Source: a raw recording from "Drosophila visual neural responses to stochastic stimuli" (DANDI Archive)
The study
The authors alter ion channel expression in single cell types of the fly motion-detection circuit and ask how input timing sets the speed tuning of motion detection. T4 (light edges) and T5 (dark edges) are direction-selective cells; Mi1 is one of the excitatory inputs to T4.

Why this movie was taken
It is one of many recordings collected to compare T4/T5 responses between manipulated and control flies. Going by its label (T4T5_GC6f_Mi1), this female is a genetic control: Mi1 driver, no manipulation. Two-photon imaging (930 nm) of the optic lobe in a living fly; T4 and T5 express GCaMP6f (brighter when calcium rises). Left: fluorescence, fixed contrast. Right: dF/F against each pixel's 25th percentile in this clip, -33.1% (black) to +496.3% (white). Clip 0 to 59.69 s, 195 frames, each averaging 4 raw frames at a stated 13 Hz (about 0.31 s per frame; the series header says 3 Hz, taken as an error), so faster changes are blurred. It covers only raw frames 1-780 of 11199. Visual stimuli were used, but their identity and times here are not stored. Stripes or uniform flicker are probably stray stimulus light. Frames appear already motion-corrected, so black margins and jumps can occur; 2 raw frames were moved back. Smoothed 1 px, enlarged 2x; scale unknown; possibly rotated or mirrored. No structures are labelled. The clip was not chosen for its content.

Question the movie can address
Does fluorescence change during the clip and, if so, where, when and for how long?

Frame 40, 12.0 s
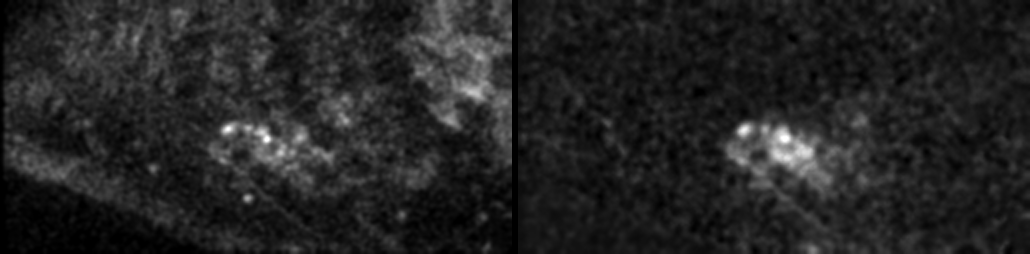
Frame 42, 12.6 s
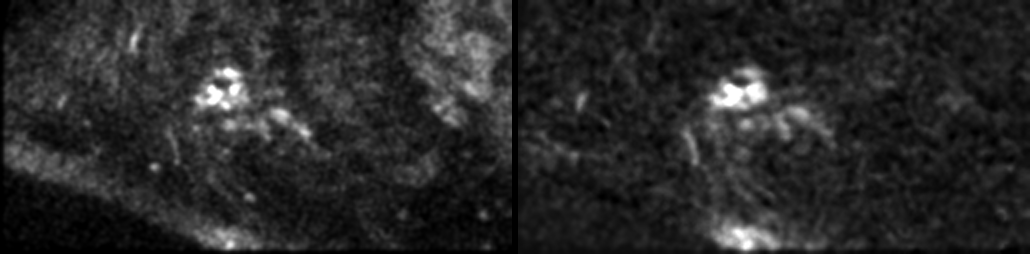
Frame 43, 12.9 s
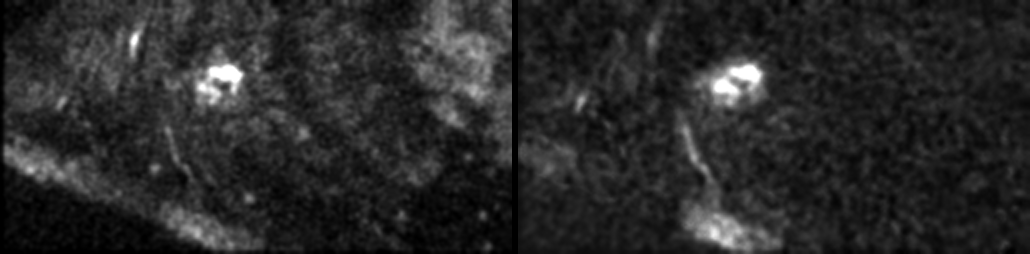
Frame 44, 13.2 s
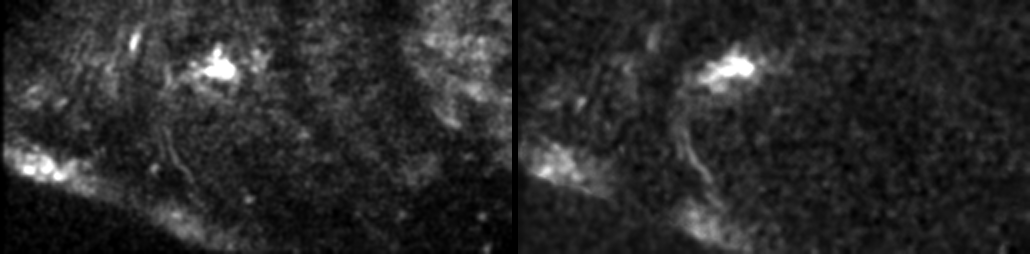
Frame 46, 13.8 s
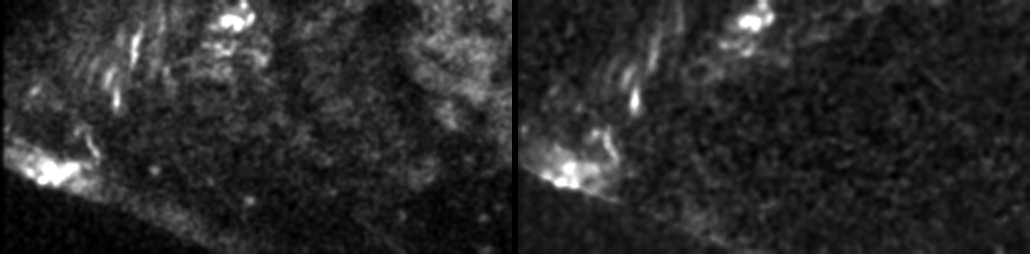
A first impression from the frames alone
The arc 'left behind' in bout one may be a weak opposite-direction response. At 12.6 s, during the inward bout, a weak arc glows beside the intense cluster. My notes read it as residue of the 12.0 s activity. In the fixed close-up, the arc lies where the intense swellings appear at 34.2 s in the outward bout, and only partly overlaps the 12.0 s cluster. By inference, terminals of the outward strip may respond weakly and briefly to inward motion. It is gone within about one averaged frame. Residual calcium in inward-strip terminals, or mixing of two layers within the optical section, could also explain it.

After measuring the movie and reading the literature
A faint arc with its own calcium rise
In one fly's visual system, part of a faint arc of nerve endings was not an afterglow: it had its own brief rise, at about a third to a half of the strength the same strip shows when activity later sweeps the opposite way.

What cannot be tested comes first. Stimulus identity, later trials, raw frames and layer labels are missing, so 'opposite direction' is inferred from the sweep of activity. A blur control came out mixed.

The question is whether the arc at 12.6 s is leftover calcium or a weak answer to the wrong direction. In bout 1 (frames 38-48) activity climbs an inner strip of neuropil; in bout 3 (106-116) it descends an adjacent outer strip. The left part of the arc lies on the inner strip and is decaying. The right part lies on the outer strip and rises on its own: 0.10, 0.34, 0.79, 0.89, 0.25 dF/F at frames 39, 40, 41, 42, 43... precisely, frames 38-44 read 0.08, 0.10, 0.34, 0.79, 0.89, 0.25, 0.13, against a quiet SD of 0.067. Across the strips a second peak appears at frame 42 in 2 of 2 bins at the arc. Pattern match with bout 3 is r=0.83, but with bout 4 only 0.17.

A held-out strip definition supports a wider event: 9 of 9 height bins exceed all quiet windows in bout 1, with a wave reversed relative to bout 3. The converse in the inner strip is weaker, with 2 of 11 bins near noise.

Against: if blur were a fixed fraction, bouts 1 and 2 should show equal outer/inner ratios. At the arc bout 1 is two to three times higher (0.64/0.24, 0.43/0.15, 0.51/0.22), but elsewhere ratios are similar or reversed (0.45/0.46, 0.22/0.61), and in rec_15982829 they are similar in all five bins. So the own response is well supported at the arc, and only possible elsewhere.

Repeats: 1 of 5 movies shows the reversed weak wave, with blur not excluded; one shows a response without a wave, one is partial, one (Tm3 control) is near noise, and the CT1-blocked fly gave no bout-1 response to test.

Averaging four frames blurs the fast timing and spreads neighbouring frames together, and 1 px smoothing plus my own 2 px smoothing adds spill-over; neither creates a rise after frame 40 or a trough between two peaks. dF/F scaling can inflate ratios in dim pixels. The clip holds about 7% of the recording, with no repeat of this sweep at this strength except one cut off at its end.

The nearest paper I opened, Haag et al. 2017, reports selectivity of about 0.8 per layer, for edges too, so small null responses are expected. What is left is a larger single-trial ratio in one fly. The source paper could not be opened.

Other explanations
1) Residual calcium: true of the left part; excluded for the right part, which rises from 0.10 (frame 40) to 0.89 (frame 42). About 3% as the full explanation. 2) Blur or mixing of the two strips in the optical section: about 17%. If blur were a fixed fraction, outer/inner ratio should be equal in bouts 1 and 2. At the arc it is not: 0.64/0.24, 0.43/0.15, 0.51/0.22 for y 100, 120, 140. Elsewhere it does not separate them: 0.37/0.36 (y 60), 0.45/0.46 (y 160), 0.22/0.61 (y 20), 0.59/0.88 (y 180). In rec_15982829 the ratios are also alike (0.54/0.39, 0.44/0.48, 0.43/0.33, 0.33/0.33, 0.48/0.44). Bout 2 may involve another cell class or depth, so this control is imperfect either way. 3) Inner-tuned fibres or terminals intermingled in the outer strip: about 8%, needs single-cell labels. 4) Outer cells answering an oblique or flicker component: about 6%. 5) Motion or display artefact: about 1%.

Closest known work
Nearest: PMC5582866 (opened), Haag et al. 2017: direction selectivity per pixel in each lobula plate layer about 0.8 for gratings and for ON and OFF edges, implying a null/preferred ratio near 0.11 (my arithmetic). Same: preferred vs null calcium in T4/T5 layers. Differs: here about 0.3 (0.28-0.48 at the arc) in a single trial, with a visible wave; the same discussion describes zero null responses, citing Maisak 2013 and Fisher 2015. Left as new: only the single-trial wave and the larger ratio, both possibly inflated by blur. PMC4978522 (opened): null-direction suppression in T4, single-column stimulation. PMC7069908 (opened): review, one direction per layer; no null wave in the passages read. PMC8371135 (opened): T5 contrast opponency; no layer null wave in the passages read. PMC5047565 (opened): layers and diagonal motion by abstract; search words gave no match.

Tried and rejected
A delay of the weak response: about one averaged frame with an oblique axis, gone with horizontal bins, so not interpretable. Registration through the lower-left band: centroids mixed in non-travelling signal. Whole-component arc region: merged with the bright cluster. The first near-field ratios and the strip definition using bout 1 carried selection bias and were replaced by the held-out test. My earlier use of bout 2 as a general argument against blur is withdrawn: it holds at the arc but not along the rest of the strip or in rec_15982829.

